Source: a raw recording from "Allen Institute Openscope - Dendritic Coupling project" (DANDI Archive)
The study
Awake, head-fixed mice, free to run on a wheel, watch a screen while a two-photon mesoscope records two depths of a visual cortical area at once. The project asks whether coupling between apical dendrites and cell bodies of pyramidal neurons depends on how well visual input matches predictions.

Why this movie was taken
It is one recording of many, not chosen for what it shows and possibly uneventful. The collection covers habituation to regular patterns and later sessions with violations; this clip has no violations. Male mouse 634402 (Cux2-CreERT2;Camk2a-tTA;Ai93, 105 days), lateromedial visual area. GCaMP6f in layer 2/3 pyramidal neurons brightens as calcium rises with activity. Left: nominal 26 µm, aimed at apical dendrites (may include upper somata). Right: nominal 171 µm, aimed at cell bodies. Contrast is fixed but set separately per panel; a bright cell can ghost at the same spot in the other panel (crosstalk). Blank screen 0 to 9.8 s, then Gabor sequences ('rotate' block; four 0.3 s images plus 0.3 s blank, every 1.5 s) to 42.6 s. Running is mostly near 0, with a 2.1 s mean of 9 cm/s at about 21 to 23 s and 5 then 3 cm/s at about 30 to 34 s. Motion-corrected and denoised by the authors; three raw frames (11.2 Hz) averaged per frame, about 0.27 s each, so single images are barely resolved. Scale not recorded; view may be rotated or mirrored.

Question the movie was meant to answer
Does fluorescence change at either depth, where and when, and is any change related to the Gabor sequences, to running or to the other plane?

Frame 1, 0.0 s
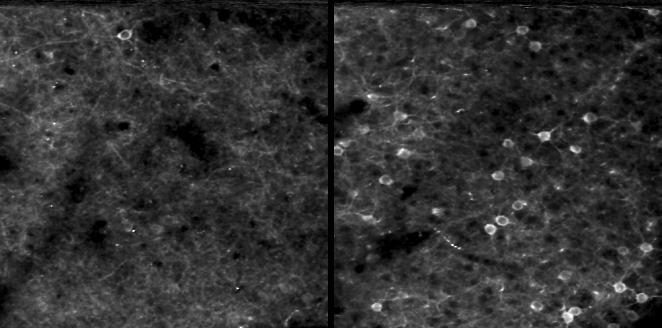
The tissue is layer 2/3 of the lateromedial visual area, where each pyramidal neuron gathers local and feedforward input mainly on its basal dendrites and, as known from other work, much of its feedback from higher areas on its apical tuft near the pia. Spikes open voltage-gated calcium channels, and synaptic or dendritic events can also raise calcium locally, so GCaMP6f can report activity in either compartment. The experiment asks how closely the two compartments follow each other; here the Gabor sequences contain no violations, so they test ordinary visual drive, alongside brief running.

In the shallow plane, fine crossing processes form a dense neuropil, mostly too tangled to assign to parent cells, with one ring-shaped soma among them. The deeper plane cuts through a few dozen labelled somata, many ringed because GCaMP is largely kept out of the nucleus, and one in the close-up extends several dendrites. Dark bands and patches are probably blood vessels and their shadows, and small round gaps in the deep neuropil are probably unlabelled cells.

The screen is blank. The brighter somata could hold more calcium or simply more indicator, so this frame gives a reference state and cannot show which cells are active.

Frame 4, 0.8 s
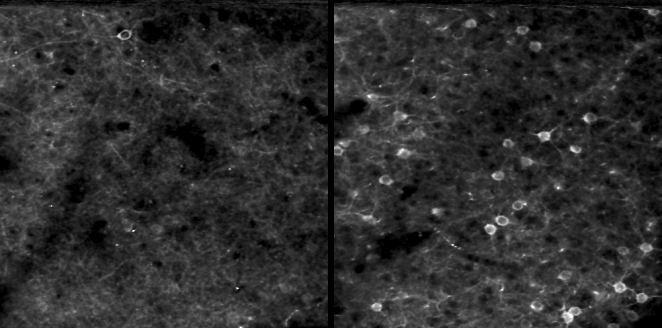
Calcium is falling in a few small processes while the deep somata hold steady, so the distinct activity is local. In the deep plane, a row of beads beside the dark vessel-like band, probably varicosities of one axon or swellings along a thin dendrite, is bright through 0.3 s and has faded clearly by 0.8 s. A short curved process higher in the same plane disappears into the neuropil by 0.5 s. A separate compact spot flares at 0.5 s and has lost most of its signal by 0.8 s. In the shallow plane, a few puncta in the close-up also fade between 0.3 and 0.5 s.

This speed fits GCaMP6f signal decaying after brief activity; the beads and curved process were active before the clip began, while the compact spot fires within it. The neuropil also dims by roughly a tenth in both planes together, a shared drift in background activity that could instead reflect a slight optical change. The screen is blank and the mouse nearly still, so the activity is probably spontaneous. No process can be traced to a soma, so coupling remains untested.

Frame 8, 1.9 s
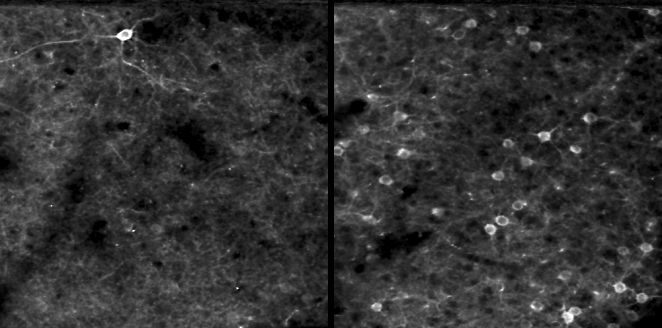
The one labelled soma in the shallow plane has just become strongly active, and calcium has risen through its dendrites as well. The soma dims slightly to about 1.1 s, creeps up at 1.3 to 1.6 s, and is very bright by 1.9 s. Its dendrites are at most slightly brighter at 1.6 s. By 1.9 s three processes stand out from the neuropil: a long one, a short one beside the dark vessel-like area, and one that bends and branches. A few thin segments further off brighten too and may belong to the same cell.

This cell-wide rise fits a few spikes followed by a burst, with backpropagating action potentials opening calcium channels in the dendrites. The weak early signal is seen first in the soma, but each frame spans about 0.27 s and thin dendrites are harder to detect, so the true order remains uncertain. The screen is blank and the mouse nearly still, so the burst is probably spontaneous.

In the deep plane, the faint ring at the matching spot is probably crosstalk. Other somata there stay steady, and the beaded process keeps fading, so coupling between planes remains untested.

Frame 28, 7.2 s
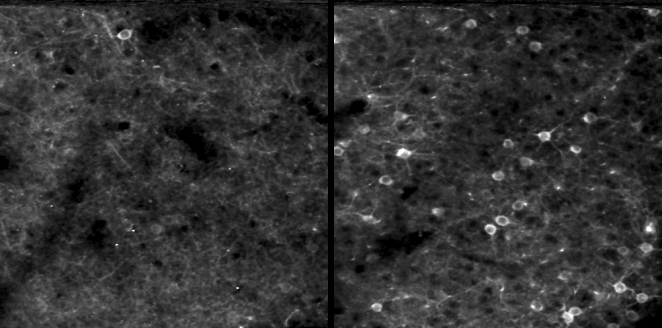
The shallow neuron goes on firing, probably in a prolonged burst, and then clears its calcium. By 2.7 s its soma and dendrites are far brighter and finer branches emerge. At 3.7 s the fine branches have dimmed, but the long process stays bright and its distal part is near its peak, so its branches do not follow one time course. By 4.6 s the dendrites have largely faded while the soma remains intense; it is near its starting level by 7.2 s. Thin dendrites probably clear calcium faster because they have more membrane per volume.

The matching deep ring rises and fades with this soma, which strengthens the crosstalk reading. At 6.2 s the reverse occurs: a deep soma flares with its proximal dendrites, and the blob at its matching shallow spot is probably its ghost, not apical activity. The compact deep spot seen at 0.5 s flares again at 6.4 s.

At 7.2 s, as that soma fades, a clustered deep structure near the tissue edge and a different shallow process beside the first soma light up in the same frame. They lie most of a field apart, so a ghost is unlikely, but one coincidence cannot show coupling. With the screen blank and the mouse nearly still, all these events are probably spontaneous.

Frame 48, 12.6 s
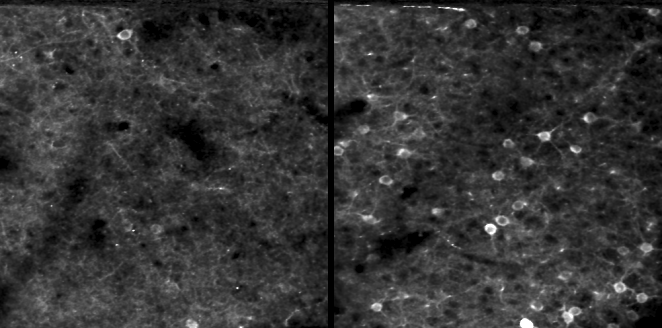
Two deep pyramidal neurons become strongly active soon after the Gabor sequences start, while most of their neighbours stay steady. The first image, at 9.8 s, evokes no visible population response, and somata are still unchanged at 10.7 s. During the second sequence, a nearly invisible soma at the tissue edge has lit up by 11.8 s and is intense by 12.6 s, when one of a pair of ringed somata also flares and fills in. A beaded process near the vessel-like band brightens over the same period. Such sparse recruitment fits spiking in narrowly tuned layer 2/3 cells, but one occurrence cannot rule out spontaneous bursts.

The shallow blob matching the edge soma is probably its ghost. A short shallow process that appears at 12.6 s has no matching deep flare, so it probably reports local or untraced dendritic activity; coupling remains unshown.

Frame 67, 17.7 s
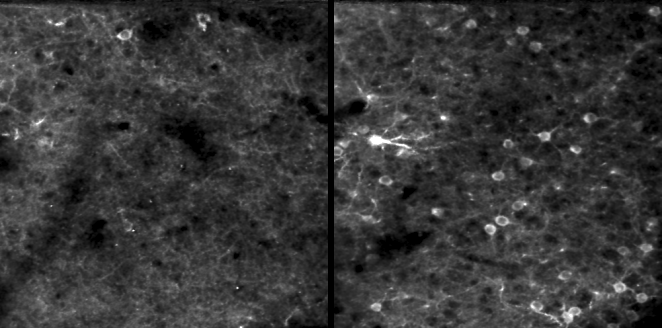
A deep pyramidal neuron, inconspicuous through 16.9 s, becomes intensely active by 17.7 s, with calcium high in its soma and thick branching dendrites. Neighbouring somata keep their appearance, so a focus shift is unlikely; a strong spike burst invading the dendrites is more probable. More distant deep segments light up too, as do short shallow processes near the overlying region. Their shapes and positions do not simply copy the soma, whose own faint ghost lies beside them, so they may be real dendritic activity, perhaps this cell's apical branches. This is a candidate for coupling, but no connecting trunk is visible.

The neuropil of both planes also brightens at 17.7 s, by roughly a tenth, so shared network drive could activate several cells together.

Another deep soma flares at 16.9 s and fades by 17.7 s. A nearby, offset shallow ring-like cluster began rising before that flare and is brightest at 17.7 s, so it is not an obvious ghost.

The two cells active at 12.6 s clear their calcium by about 16 s despite further sequences, which weakens the visual-response reading. The beaded process peaks at 14.2 s, along with beads across the vessel, favouring an axon. The mouse remains nearly still.

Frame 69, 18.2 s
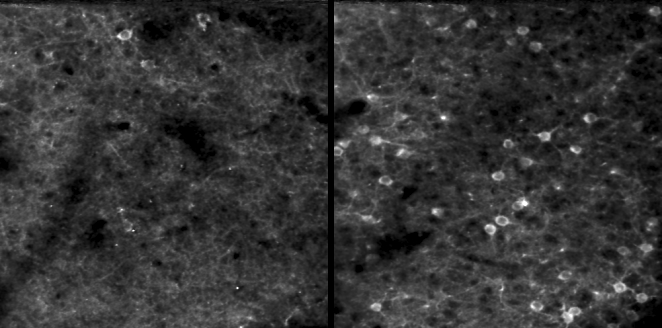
The deep neuron that flared at 17.7 s was probably firing a brief burst, because it clears most of its calcium within about half a second. By 17.9 s its finer dendrites have sunk into the neuropil while its soma and thickest dendrite still stand out; by 18.2 s the soma is close to its neighbours in brightness. As in the earlier shallow cell, thin branches empty first. Neighbouring somata stay steady, again arguing against a focus shift.

The distant deep segments and the overlying short shallow processes fade over the same interval. This shared rise and fall keeps them as candidate apical branches of this cell, but without a trunk, brief activity shared by several cells explains it equally well.

A bright spot beside one deep ringed soma strengthens, and a small shallow cluster appears near the labelled soma at 18.2 s; neither has an obvious counterpart in the other plane. The flare fell within a Gabor sequence, but earlier sequences had left this cell inconspicuous, so a visual response remains unproven.

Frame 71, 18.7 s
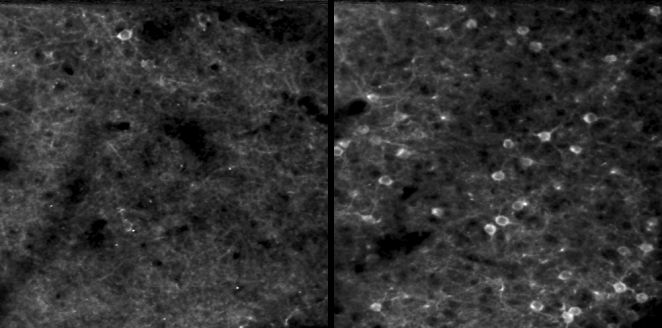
Recovery from calcium transients dominates, while one new deep cell switches on. A deep soma with a thick dendrite, probably the cell that burst at 17.7 s, fades from 18.2 s until it is dimmer than most neighbours at 18.7 s, with its dendrite still faintly visible. The spot beside one ringed soma loses most of its brightness by 18.5 s, while the ring itself changes little. That spot probably belongs to a crossing process or other local compartment, not to this cell's spiking. The neuropil of both planes dims over the same interval, so background activity is falling together at the two depths.

In the shallow plane, the offset ring-like cluster has declined steadily since 17.7 s, still holding about half its rise at 18.5 s and a third at 18.7 s. It therefore outlasts the deep soma that flared at 16.9 s, which weakens a link between the two.

At 18.7 s a previously inconspicuous deep soma appears as a ring far from these cells, with no shallow counterpart, fitting the onset of spiking. It falls in the blank just after the fourth image, so a response to a late image is possible, but one occurrence cannot show it.

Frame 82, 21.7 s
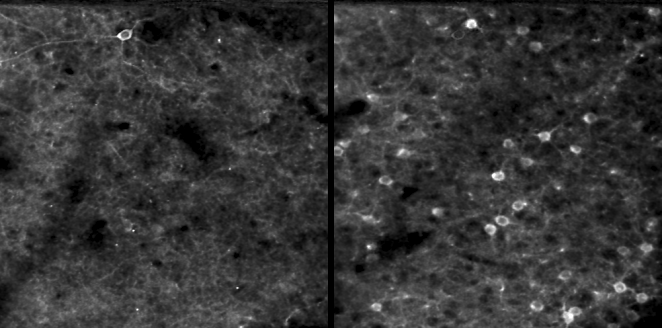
Activity broadens around the first running bout, with the labelled shallow neuron and two deep neurons brightening by 21.7 s as the neuropil of both planes begins to rise together. One of the deep somata, near the tissue edge, flares and fills in; the other brightens more modestly, and most neighbours stay steady. Running-related arousal could raise network drive at both depths, though earlier flares came without running. The faint deep ring matching the shallow soma is again probably its ghost.

The labelled shallow soma had dimmed to about its lowest level at 20.3 to 20.6 s, so this rise starts from a quiet state. A process near the tissue corner brightens from 19.8 s, peaks at 20.6 s and has faded greatly by 21.1 s, before this soma and its long process become bright. If it is a branch of this cell, it suggests local dendritic calcium preceding somatic firing; it may instead belong to another neuron. A second, soma-sized ring at the far shallow edge also peaks at 20.6 s, with no matching deep flare, so it is probably another upper soma. Separate short processes near the vessel flare at 20.3 s without an obvious deep partner.

The spot beside the ringed deep soma re-flares at 19.3 s. The deep soma noted at 18.7 s is gone by then and absent in the equivalent blank at 21.7 s, weakening a late-image response.

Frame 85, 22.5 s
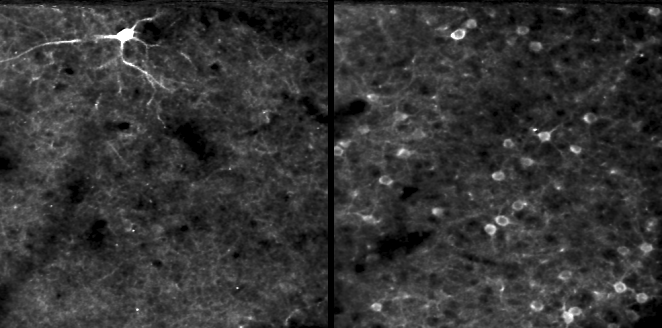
Running is accompanied by a brief field-wide calcium rise, and the labelled shallow neuron fires harder on top of it. The neuropil of both planes brightens together by roughly a sixth, peaks at 21.9 s and is near its starting level by 22.5 s. Deep somata change proportionally less, so brighter illumination alone fits poorly; shared drive to dendrites and axons is more likely. In primary visual cortex, locomotion raises excitatory responses during visual stimulation (PMC5030095).

The shallow soma intensifies first, by 21.9 s, and its dark centre is lost by 22.2 s. The thick proximal dendrites keep brightening while thinner branches emerge further out, reaching toward the large dark area by 22.5 s. This filling probably reflects calcium summing over successive backpropagating spikes, with weak distal signals becoming detectable last. The corner process does not rise with these branches, which weakens the suggestion that it belongs to this cell.

The edge soma and its deep partner fade by 21.9 s, so the shared rise does not become sustained firing across cells. The deep ring that brightens is again probably the shallow soma's ghost.

The burst began before this Gabor sequence, and a similar one occurred without running or images, so neither is clearly its cause.

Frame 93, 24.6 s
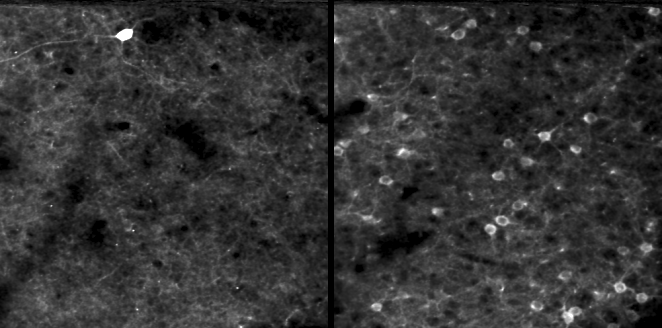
The labelled shallow neuron has ended its strong burst and is clearing calcium, dendrites first. Its long process keeps brightening, especially distally, to about 23.6 s while finer branches toward the large dark area already fade. By 24.4 s both main dendrites have dropped sharply, while the soma is still intense at 24.6 s. The long process also outlasted the fine branches in the first burst, so branch thickness, local excitability or local input probably shapes its calcium repeatably.

The matching deep ring fades from 23.8 s, as a ghost should. It kept a dark centre, so the shallow soma's lost centre, noted earlier, may be display saturation, not nuclear calcium.

Calcium falls after running has ended and partway through a Gabor sequence, so images alone do not sustain this burst; a lagging running effect remains possible.

At 23.0 to 23.3 s, several short shallow processes flash together with a compact deep spot, and all are fading by 23.6 s. The spot lies more than a soma's width from the nearest shallow segment, so a simple ghost is unlikely. They could share a dendrite or an input, but one appearance leaves coupling unproven. By 24.6 s a curved deep process has brightened without an obvious active soma.

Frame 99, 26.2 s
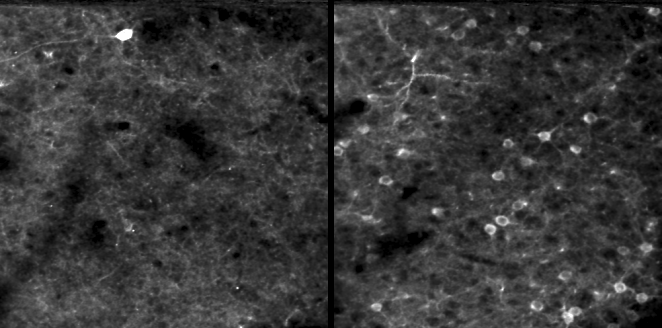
A deep dendritic tree fills with calcium almost at once. Until 26.0 s it is only a faint forked process; by 26.2 s a thick stem and several branches stand out together, while neighbouring somata stay steady, so a focus shift is unlikely. The stem includes the curved process noted at 24.6 s, which was faint but persistent. No ringed soma lights up with it, so the cell body probably lies out of plane near the bright end of the stem. A spike burst invading the tree fits best, though a widespread dendritic event is possible.

Short shallow processes brighten at 26.2 s too, some of them offset from this tree and unlike it in shape. They are candidates for coupling, not proof. Other shallow puncta flash at 25.2 s without a comparable deep event.

The shallow soma regains its dark centre at 25.2 to 26.0 s, then brightens and fills again, suggesting renewed spiking with its dendrites little changed.

The tree fires in the blank after the fourth image, too few occurrences to call a visual response.

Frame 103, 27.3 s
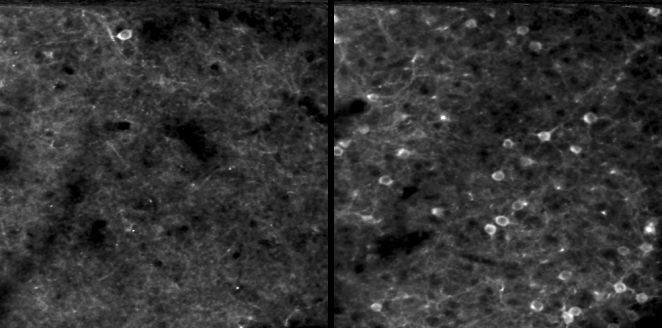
The deep dendritic tree's burst is over almost as soon as it began. Its branches reach further at 26.5 s, then lose most of their calcium by 26.8 s as a new Gabor sequence gets under way, while the thick stem empties more slowly and is still faintly visible at 27.3 s. That order again fits faster clearance in thin branches. The neuropil of both planes also peaks at 26.5 s and recovers by 27.3 s, so a shared rise can occur while the mouse is still, and short shallow processes that flashed with the tree may reflect shared drive as well as one cell's branches.

The labelled shallow soma also recovers, regaining its dark centre by 26.8 s as its long process fades; the matching deep ring disappears, as a ghost should. A different process beside this soma brightens from 26.8 s and peaks at 27.3 s, exactly when the clustered deep structure near the far tissue edge flares. The same two structures lit up together at 7.2 s. This repeated pairing makes them a good candidate for linked activity across planes, but they lie most of a field apart, so shared input is likelier than one neuron.

One deep soma fills briefly at 26.8 s, and a compact deep spot flares at 27.3 s without an obvious shallow partner.

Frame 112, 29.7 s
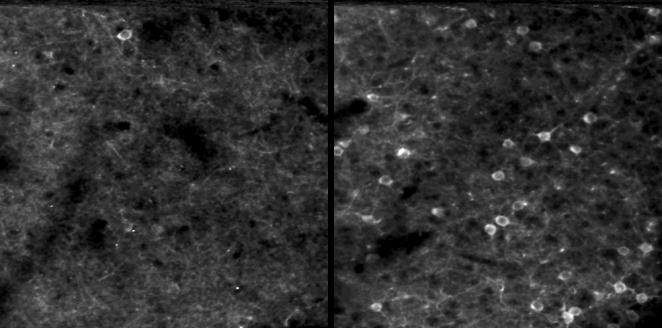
Activity in the deep plane passes from one small group of structures to another, with no shared population response. The far-edge cluster that flared at 27.3 s has lost most of its calcium by 27.8 s, leaving faint separate spots. The compact spot lasts longer, staying bright to 28.1 s and fading from 28.4 s, while other isolated spots flash at 28.9 s, one beside a ringed soma. These local signals fit small dendritic or axonal compartments, perhaps activated synaptically, as nearby somata hold steady.

One deep soma, probably the cell that flared at 6.2 s, brightens at 29.4 s and fills further at 29.7 s. Renewed spiking is likely. Its rise starts as a new Gabor sequence begins and just before or as the second running bout starts. The same cell fired earlier with the screen blank and the mouse still, so neither is needed to drive it. No obvious shallow partner appears.

In the shallow plane, the process beside the labelled soma fades by 27.8 s while the soma remains a clear ring, supporting a separate local event or another cell's dendrite.

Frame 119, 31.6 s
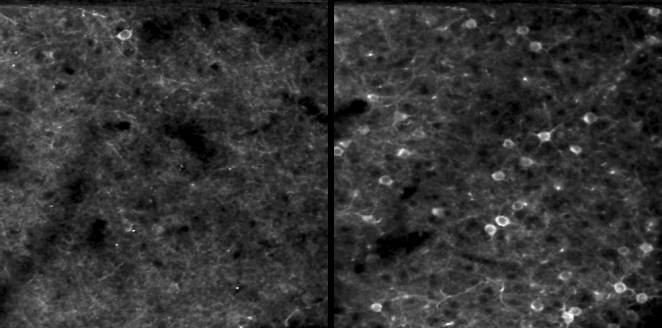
Two deep neurons probably fire brief spike bursts close together as the second running bout begins, while most neighbours stay steady. A compact structure rises at 30.2 s and flares into a filled, soma-sized blob at 30.5 s, as a ringed soma near the tissue edge starts to brighten; that soma peaks at 30.8 s. Both have lost most of their added calcium by 31.1 s and are near their starting levels by 31.6 s. The compact structure may be the tip of a soma lying mostly out of plane, or a thick dendrite. The shallow spot that appears at 30.5 s matches its position, so it is probably a ghost.

The soma intense at 29.7 s has already cleared much of its calcium by 30.0 s. A long, thin deep dendrite emerges by 31.1 s and stands out at 31.6 s, when one of the paired somata brightens modestly; no link is visible. The labelled shallow soma stays steady, so running does not reliably drive it. The neuropil of both planes sinks to a low near 30.8 s and is rising together by 31.6 s, during the bout.

The 30.5 s flares fall around the fourth image and following blank, but the compact structure also flared at 6.4 s with the screen blank and the mouse still, so neither is required.

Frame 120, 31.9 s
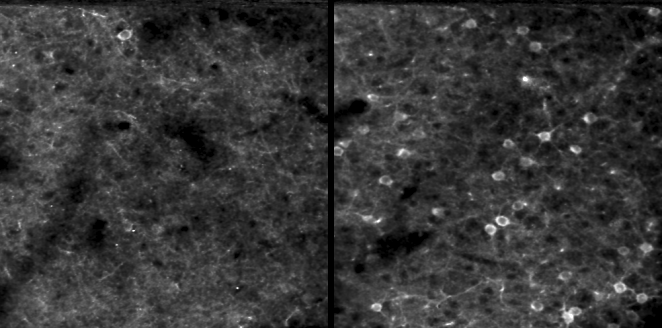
Activity spreads across both planes during the second running bout, as the neuropil at the two depths brightens together and many small structures switch on. Its rise since 30.8 s is now about a quarter in the shallow plane and somewhat less in the deep plane. Somata keep their shapes, so a focus shift is unlikely and shared drive fits better.

A compact deep structure, a different one from that of 30.5 s, grows from a small spot at 31.6 s into a bright core with a dim halo at 31.9 s. The halo fits a soma mostly out of plane or a thick dendrite. It flares near the fourth image, as the earlier structure did, but each cell offers one such occurrence and running overlaps both.

A thin, beaded process also brightens between this structure and a multipolar-looking soma. It points toward that soma, whose brightness hardly changes, so it may carry a local dendritic event or belong to another cell.

In the shallow plane, a short process beside a small vessel-like gap brightens, with no obvious deep counterpart, and a dim spot at the new structure's position is probably its ghost. The labelled soma stays steady, and the long deep dendrite persists without strengthening, so coupling remains unshown.

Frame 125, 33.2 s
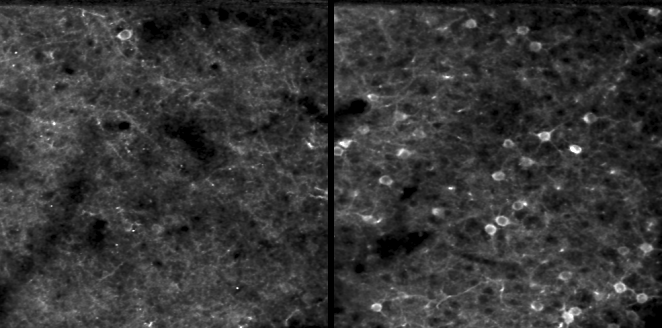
Many separate processes and a few cells carry calcium transients together as slow running continues, while the labelled soma stays a steady ring. The neuropil of both planes peaks at 31.9 to 32.1 s and stays raised to about 33.2 s. At 32.1 s short segments are lit across much of the shallow plane, and several deep structures are active as well. Shared drive linked to arousal could produce such a wave, and visual input may add to it.

A process along the tissue edge close to the labelled soma flares by 32.1 s and has largely faded by 33.2 s. It is not the corner process of the first running bout, and no burst follows in the labelled soma, so it probably belongs to another neuron. The process beside the small vessel-like gap, only faint at 31.9 s, lights up along its length at 32.4 to 32.7 s, then clears by 33.2 s. A dendritic event or backpropagating spikes from an unseen soma could explain each.

In the deep plane, the compact structure and beaded process fade early, and a crescent-shaped structure flares at 32.1 s and decays gradually. At 33.2 s one deep soma fills abruptly, probably a new spike burst, as an edge structure and separate shallow edge processes brighten without matching positions. Coupling remains unproven.

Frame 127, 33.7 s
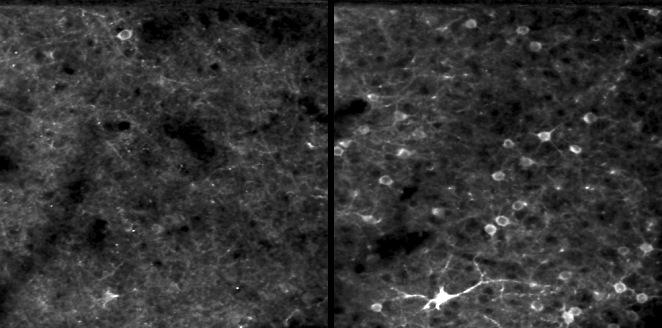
A deep pyramidal neuron that did not stand out at 33.2 s fires what is probably a strong spike burst, and calcium rises through both soma and dendrites. By 33.5 s its soma, thick proximal dendrites and forked main dendrite are bright; by 33.7 s the soma is brighter still and finer branches show more clearly. Neighbouring somata hold steady, so a focus shift is unlikely. The long, thin dendrite noted from 31.1 s probably belongs to this cell, so weak calcium or resting indicator may have made it visible before the burst. Somatic and dendritic onset cannot be ordered at this frame rate.

A star-shaped shallow blob appears at 33.7 s directly matching this soma in position and outline, so it is probably its ghost. No separate shallow branch clearly joins in, leaving coupling to the apical tuft unshown.

The soma that filled at 33.2 s is already clearing calcium, as are the edge structures at both depths. The new burst starts around the fourth image during slow running, so neither cause can be singled out.

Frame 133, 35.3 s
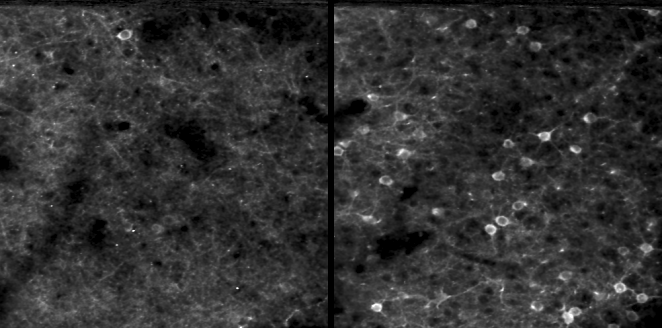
The deep pyramidal neuron's burst has ended, and its calcium clears from the thin branches first. By 34.0 s the finer branches have largely faded while the soma remains intense. By 34.5 s the soma has dropped sharply, and by 35.3 s it is only a faint multipolar outline with a weakly visible main dendrite, fainter than many neighbours. Those neighbours hold steady, which favours calcium clearance over a focus shift. A short process near the dendritic fork stays bright, so it probably belongs to another cell.

The star-shaped shallow blob fades with this soma and is gone by about 34.5 s, as a ghost should; no apical branch joins in.

A deep ringed soma nearby fills by 34.3 s, dims, and brightens again at 35.3 s. The paired ringed somata, one of which brightened at 31.6 s, now hold steady. Shallow puncta flash at 34.5 to 34.8 s without an obvious deep partner. The neuropil of both planes has returned to its usual level as running ends, and the remaining activity is staggered through the next Gabor sequence, so coupling remains unshown.

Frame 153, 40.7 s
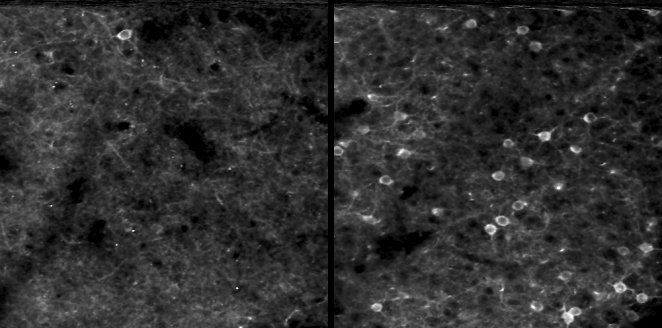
Several shallow dendrites probably share a brief calcium event while both planes are otherwise quiet. Around the large dark, vessel-like area, several separate short segments, unremarkable at 38.0 s, are bright together at 38.8 s, with fainter ones further away; all have faded by 39.9 s. They may be pieces of one branching tuft passing through the plane, invaded by spikes or a dendritic event, or several cells active together. A process near another dark patch is already bright at 38.0 s, so it probably belongs to a separate event.

A deep elongated spot brightens from 38.0 to 38.8 s, but its position does not match the shallow segments. At 40.2 s a short shallow process lights up, and at 40.4 s the compact deep structure that flared at 30.5 s brightens roughly below it, differing in shape. The deep structure's earlier flares left this shallow process unchanged, so they are a weak coupling candidate.

The deep multipolar cell and the soma bright at its side fade further by 37.2 s; the labelled shallow soma stays steady. With the mouse nearly still, running is unlikely to explain the flash, and earlier sequences evoked no comparable one.

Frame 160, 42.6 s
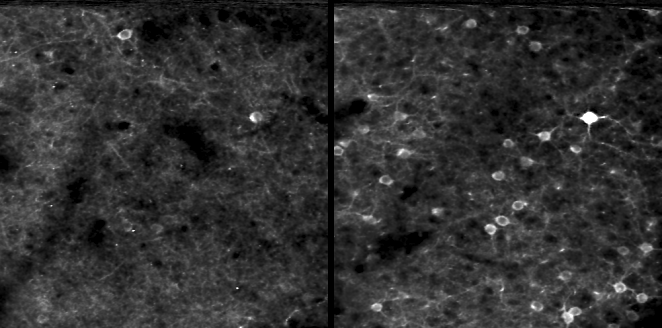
A deep pyramidal neuron builds up calcium in steps, probably a few spikes followed by a strong burst. Its ringed soma is at most slightly brighter at 41.2 s, clearly brighter with its proximal dendrites by 41.8 s, then climbs slowly until 42.3 s. By 42.6 s the soma saturates the display and its dendrites stand out well beyond the cell body. Neighbouring somata hold steady, which argues against a focus shift. A long thin process nearby brightens too, but no link to this soma is visible.

The shallow blob at the matching spot repeats this soma's ring and dark centre and tracks its rise, so it is probably its ghost and not evidence of apical activity. The short shallow process and compact deep structure of 40.4 s have both faded by 41.0 s, without a traced connection.

The mouse is nearly still. The main jump falls in the blank after the fourth image, as some earlier flares in other cells did. However, this same soma also filled more weakly at about 4.3 s, with the screen blank, and at 26.8 s, near the start of a sequence, so it does not keep to a late-image timing and a visual response remains unproven.

